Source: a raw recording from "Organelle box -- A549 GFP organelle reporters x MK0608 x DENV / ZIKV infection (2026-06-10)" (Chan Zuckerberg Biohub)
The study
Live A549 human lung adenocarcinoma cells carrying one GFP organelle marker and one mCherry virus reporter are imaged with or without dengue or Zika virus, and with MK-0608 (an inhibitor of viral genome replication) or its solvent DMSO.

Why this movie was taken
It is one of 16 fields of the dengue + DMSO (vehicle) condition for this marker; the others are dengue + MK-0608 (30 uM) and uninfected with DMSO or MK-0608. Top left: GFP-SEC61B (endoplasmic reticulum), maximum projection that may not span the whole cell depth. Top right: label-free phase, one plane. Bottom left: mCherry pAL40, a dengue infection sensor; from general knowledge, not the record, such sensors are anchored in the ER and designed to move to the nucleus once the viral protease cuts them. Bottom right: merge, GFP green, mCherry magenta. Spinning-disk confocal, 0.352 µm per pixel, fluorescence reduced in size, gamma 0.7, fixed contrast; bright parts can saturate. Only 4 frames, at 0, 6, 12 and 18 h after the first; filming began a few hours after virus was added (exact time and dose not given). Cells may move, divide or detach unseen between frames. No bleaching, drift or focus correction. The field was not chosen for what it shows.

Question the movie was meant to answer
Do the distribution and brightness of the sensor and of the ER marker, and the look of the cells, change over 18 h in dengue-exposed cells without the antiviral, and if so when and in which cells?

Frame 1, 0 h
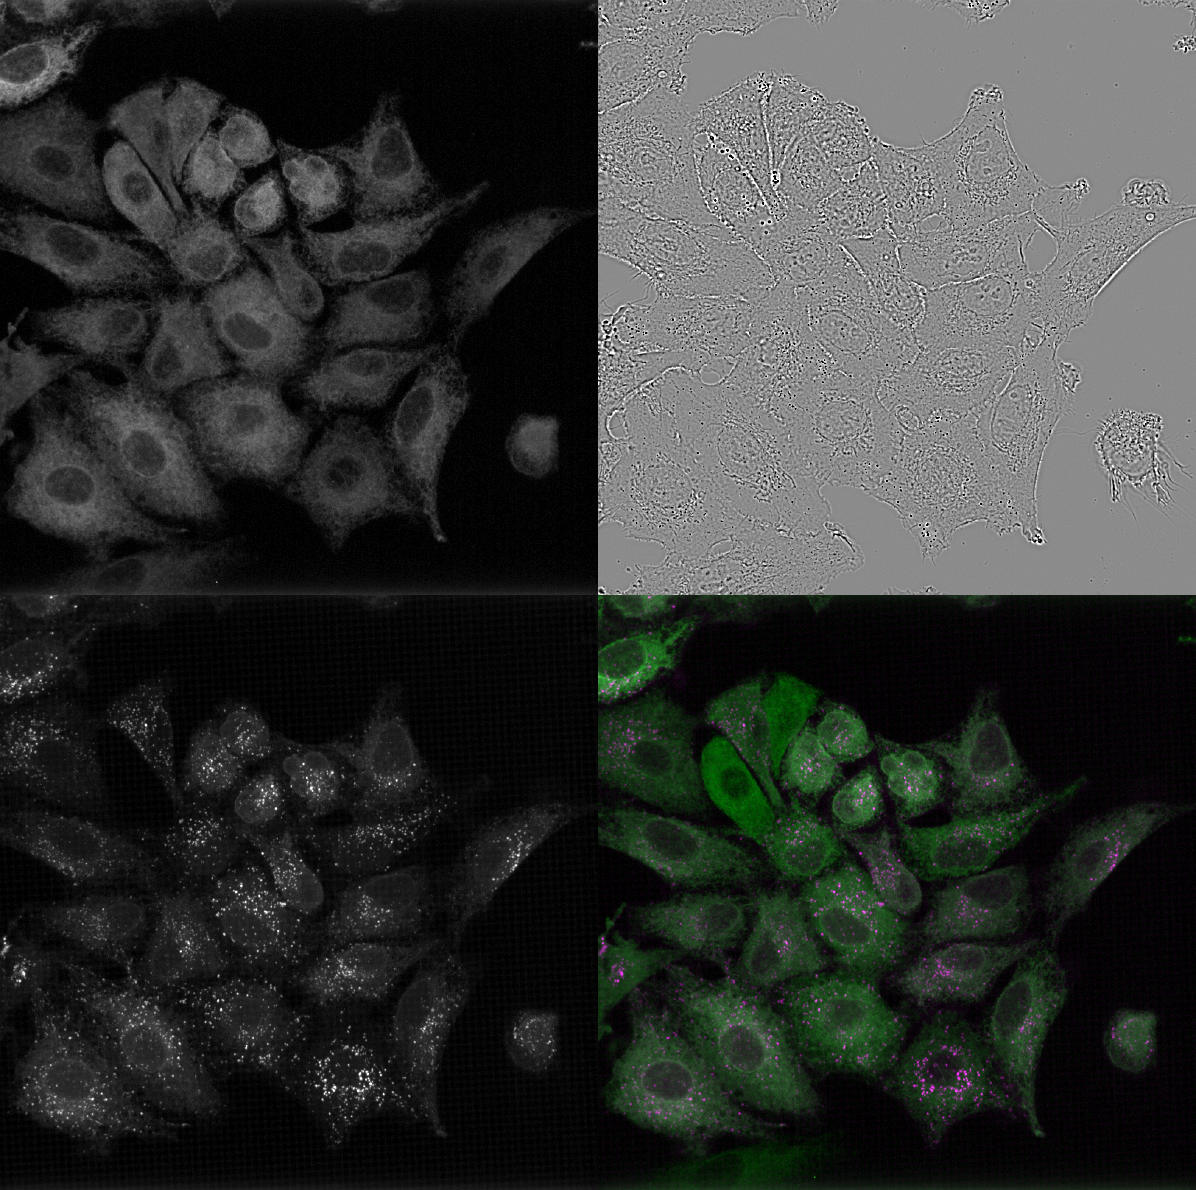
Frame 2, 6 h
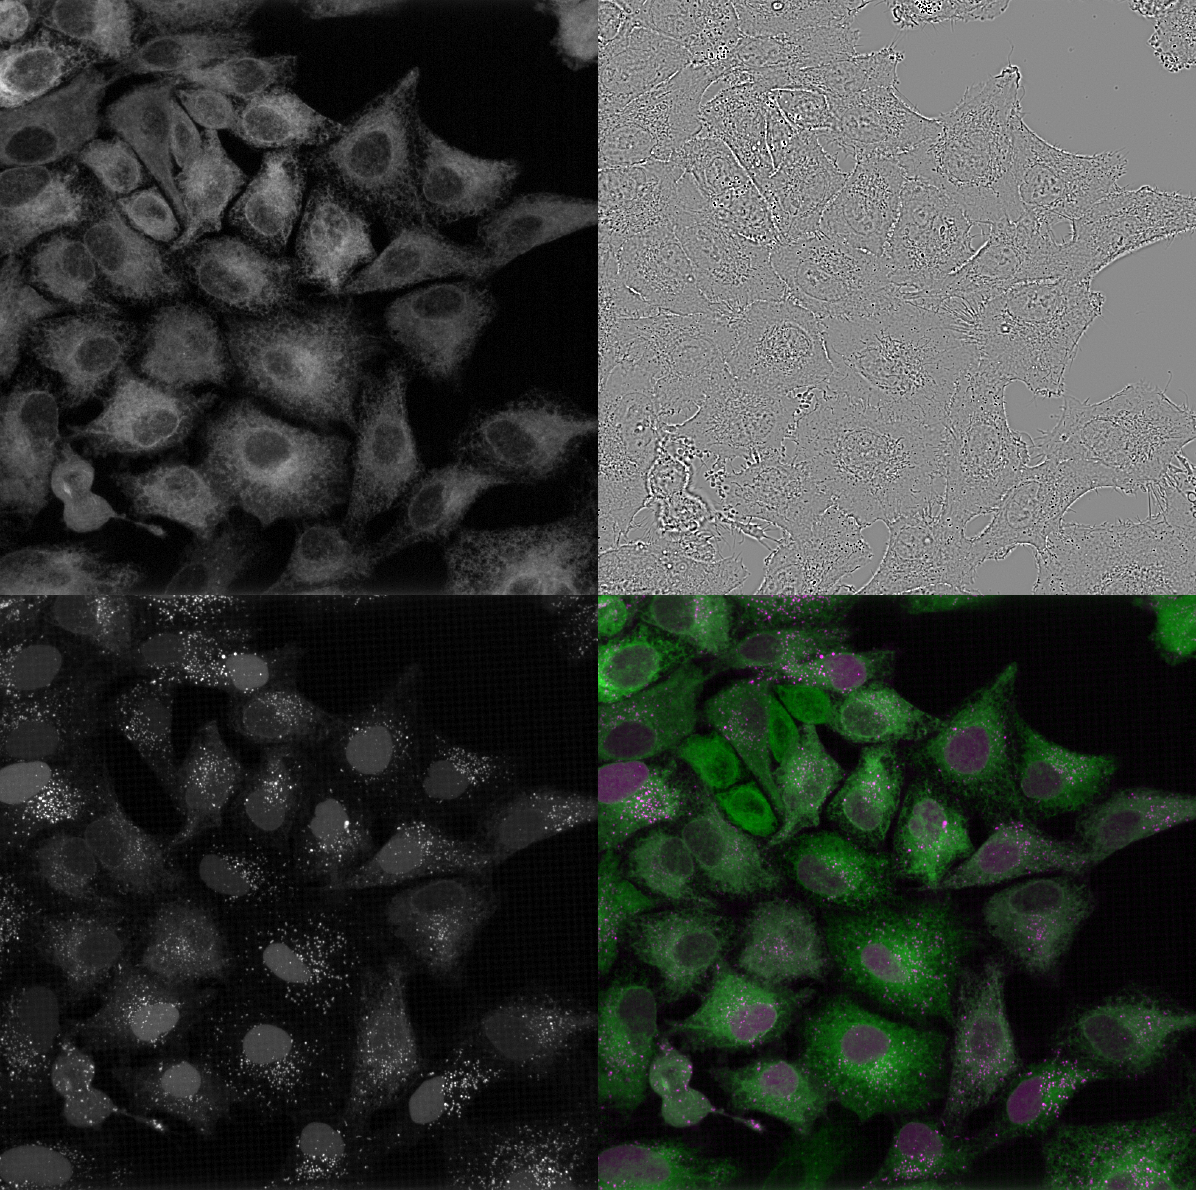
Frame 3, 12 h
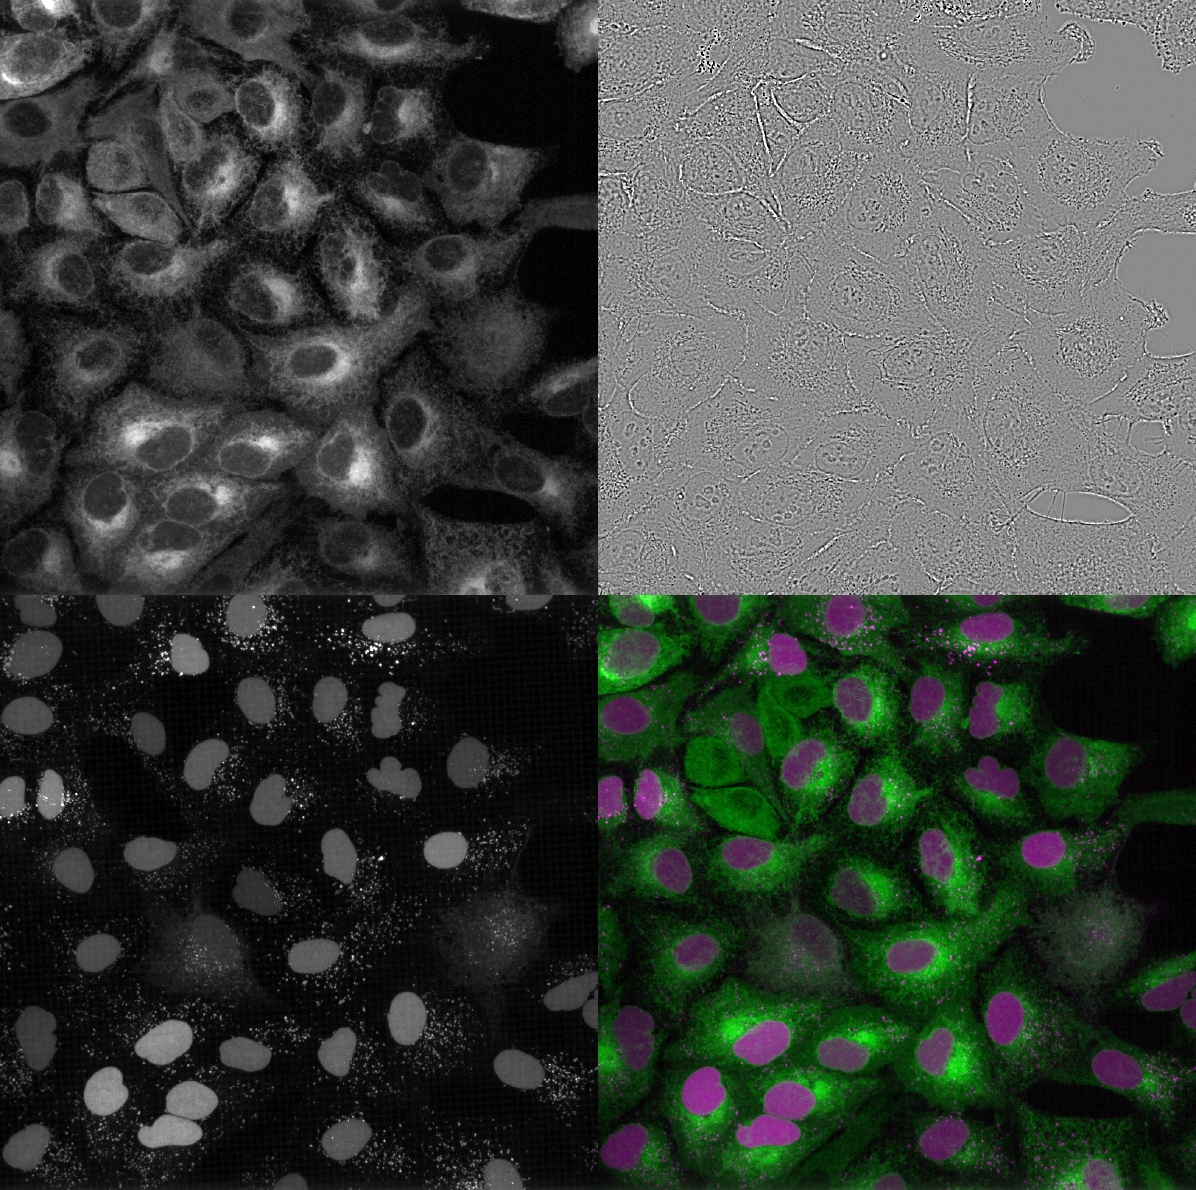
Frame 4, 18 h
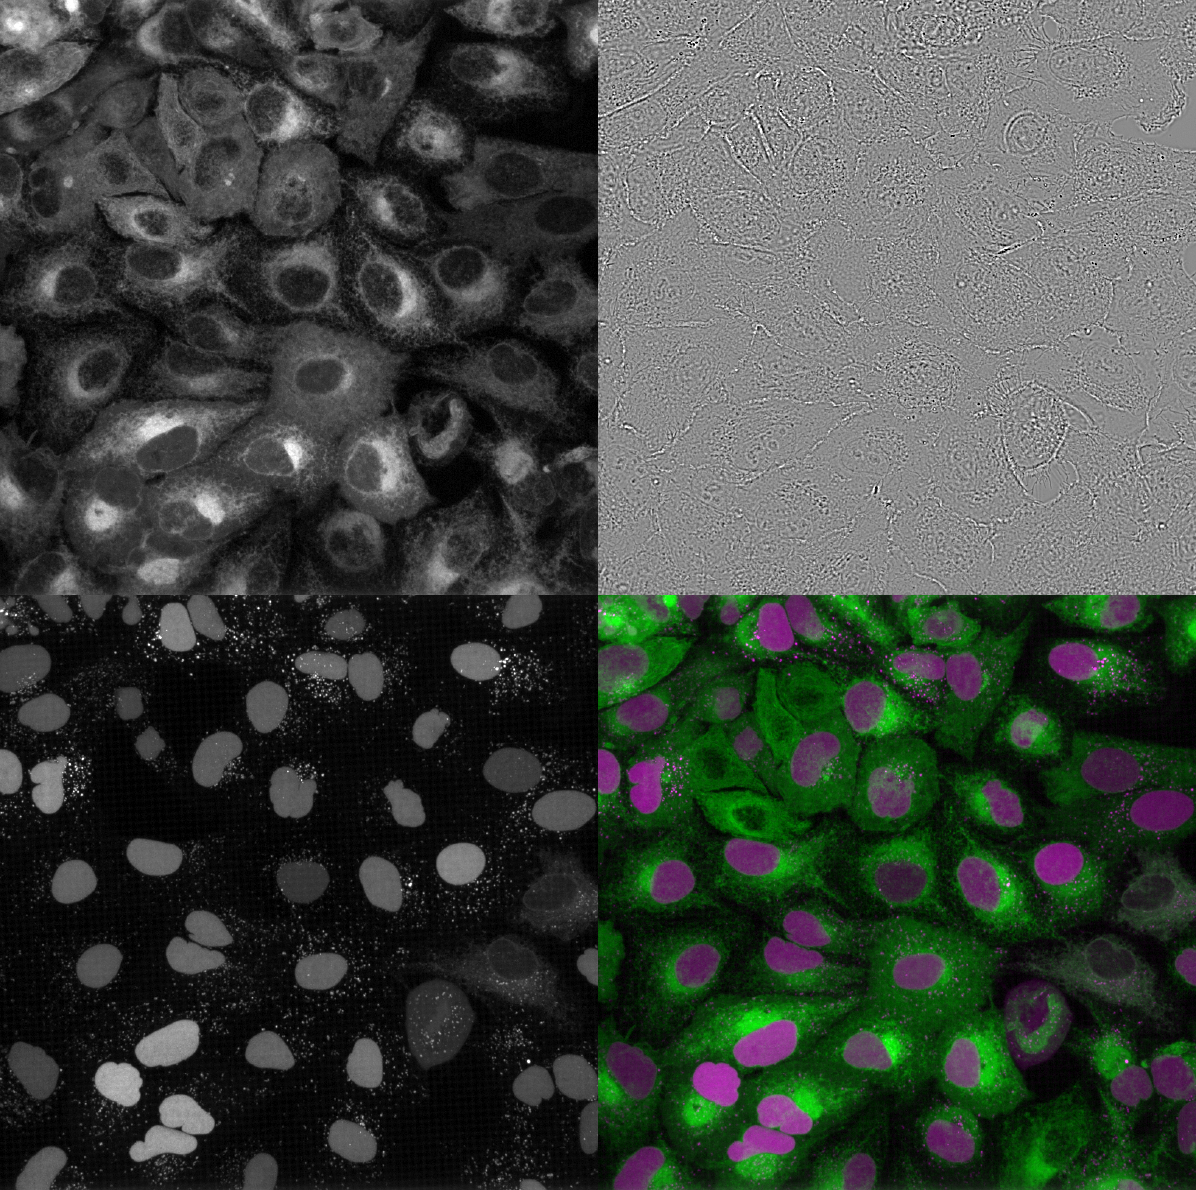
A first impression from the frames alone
Switched cells lose the SEC61B mass and the visible ER network while a neighbour keeps both. Seen: at 12 h these cells have filled nuclei and a bright juxtanuclear SEC61B mass. At 18 h SEC61B is nearly even out to smooth, broad cell edges, and the brightest ER has about halved. Established: flaviviruses remodel ER, and infection can alter ER turnover and shaping. Inference: the mass may be a reversible or terminal stage, ending in vesiculation, ER breakdown, mixing of lumen and cytosol, or premitotic reorganisation. Local thickening in a piled-up cluster could also blur the network, so the optical explanation stays open.

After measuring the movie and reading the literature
Some dengue-infected cells lose their bright ER mass
Between 12 and 18 hours, about 6 of 83 followed dengue-switched cells lost most of the bright clump of endoplasmic reticulum beside the nucleus, leaving the marker spread almost evenly out to smooth cell edges.

Dengue gathers host ER beside the nucleus, and here most switched cells keep that bright SEC61B mass from 12 to 18 h. The first reader's two cells do not. Both can be followed by position and nuclear shape. Their brightest ER roughly halves (p99 570->326, 609->286), while the ring mean falls about 5% and unevenness drops from 0.60 to 0.19 and 0.83 to 0.36. The neighbour goes 589->666. A third cell outside the cluster does the same, falling 605->402.

How common is it? Of 82 massed cells tracked in four dengue fields, nine were flagged and five are clear by eye; the third cell, missed by the tracker, makes 6 of 83. Nineteen of 82 went the other way, brightening by over 20%. So it is a minority event, seen in three of four fields of one well.

The test the claim most needs, a full z-stack, cannot be run: the movie holds only a projection of unknown depth, so a mass outside the range or an overlying cell could still produce part of this. Two measurements favour that reading: puncta contrast fell in both cluster cells, and one gained nuclear GFP. Simple blur is excluded as the whole cause. Blurring the 12-h image until the peak matches destroys far more texture than is lost (0.009 against 0.132 in the first cell), and nuclear edges stay equally sharp. Nuclei do not shrink and phase shows no rim. Freed GFP is unlikely in two of the three main-field cells, whose nuclei stay darker than cytoplasm, unlike soluble-looking clones; the second cell cannot be judged.

Uninfected and MK-0608 cells are also fairly even at 18 h and overlap the second cell's values. The refutation test is therefore partly met for even ER as such. Loss of a mass could not be tested there, because those movies had few or none to lose; dependence on infection is thus untested.

I favour a real change of ER into a finer, even form (inference). Seen is the redistribution; untested are its cause, reversibility, ER turnover, viral cleavage of shaping proteins, lumen mixing and death.

The record has no paper. The nearest work opened shows ER converging into the central compartment (PMC10754076); another shows perinuclear ER rising with sensor switching (PMC9640912). In the passages read and nine searches I found no report of the central mass dispersing in living dengue-infected cells. Imaging every 10-15 min in full-depth stacks, with a luminal marker and final dsRNA stain, would decide.

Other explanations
1. Projection geometry: mass outside the projected range, taller cell, or overlap by a neighbour (22%). For: depth unknown; A touches the even sensor-poor group; B's nuclear GFP rises 124->153, so ER may overlie it; sensor-puncta contrast falls in A (214->134) and B (367->212), not C (258->252). Against: in-plane blur test and edge sharpness; C and the other-field cells. Deciding test, the full z-stack, is not available.
2. Return to ordinary crowded-cell ER, through ebbing replication or an approach to division (part of the best explanation, about a quarter of it). For: hand-picked MK-0608 and uninfected cells have CV 0.22-0.46, texture 0.17-0.23, overlapping B; the uninfected field smooths with crowding, 0.191->0.150. Against: A and C are smoother in the same measure (0.118, 0.086); no mitotic figure in them.
3. GFP freed into the cytosol (10%). For: near-uniform cytoplasm, C's texture close to clone level. Against: soluble-looking clones have nucleus about equal to cytoplasm, while nuclear level over ring mean is 0.64 in A and 0.58 in C at 18 h. B (1.13) cannot be judged, probably ER over the nucleus.
4. Early lytic change with ER vesiculation (8%, could also cause the best explanation). For: smooth outlines; larger nuclei, but massed cells also grow (median +11%). Against: nuclear reporter retained. Filming ends.
5. Wrong identity, saturation or display scaling: under 5% for A and B.

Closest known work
PMC10754076 (opened, passages only), nearest: live super-resolution of ZIKV, DENV in supplement; ER gathers into a perinuclear main replication compartment by growth and merging; many small compartments disappear as the central ones form; division rarely recorded. Same: formation of a central ER mass. Differs: passages read do not report the central mass dispersing.
PMC9640912 (opened, passages only): sensor plus ER marker in DENV-infected U2OS; perinuclear ER signal rises over 20 h. Same: sensor type, ER gain. Differs: no loss in passages read.
PMC11938384 (opened, passages only): a tumoricidal complex removes peripheral ER network and vesiculates ER in A549. Same: network loss in A549. Differs: no virus; ER collapses inward, the opposite direction.
PMC12699421, PMC13577408 (abstracts only): atlastin-2 tethering needed for flavivirus replication; a lead only.
Left as new: loss of the central mass in individual sensor-switched, dengue-exposed cells.

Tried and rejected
Whole-field even fraction did not discriminate: soluble-looking GFP clones dominate it. Coarse CV at 18 h does differ by field (dengue 0.43-0.49, MK-0608 0.35, uninfected 0.30). A CV threshold gave 8 mass->even calls, 6 at 12-18 h, some not the same event (C_1_10 569,156 already even at 12 h; 99->91,210 probably a rounded or dying cell), and 3 even->mass calls at 12-18 h not checked by eye; replaced by the paired count with crops. Over 6-12 h only 1 of 23 massed cells met the 25% rule, not checked by eye. First ring script failed. The first version of this report said eight searches; the number is nine.

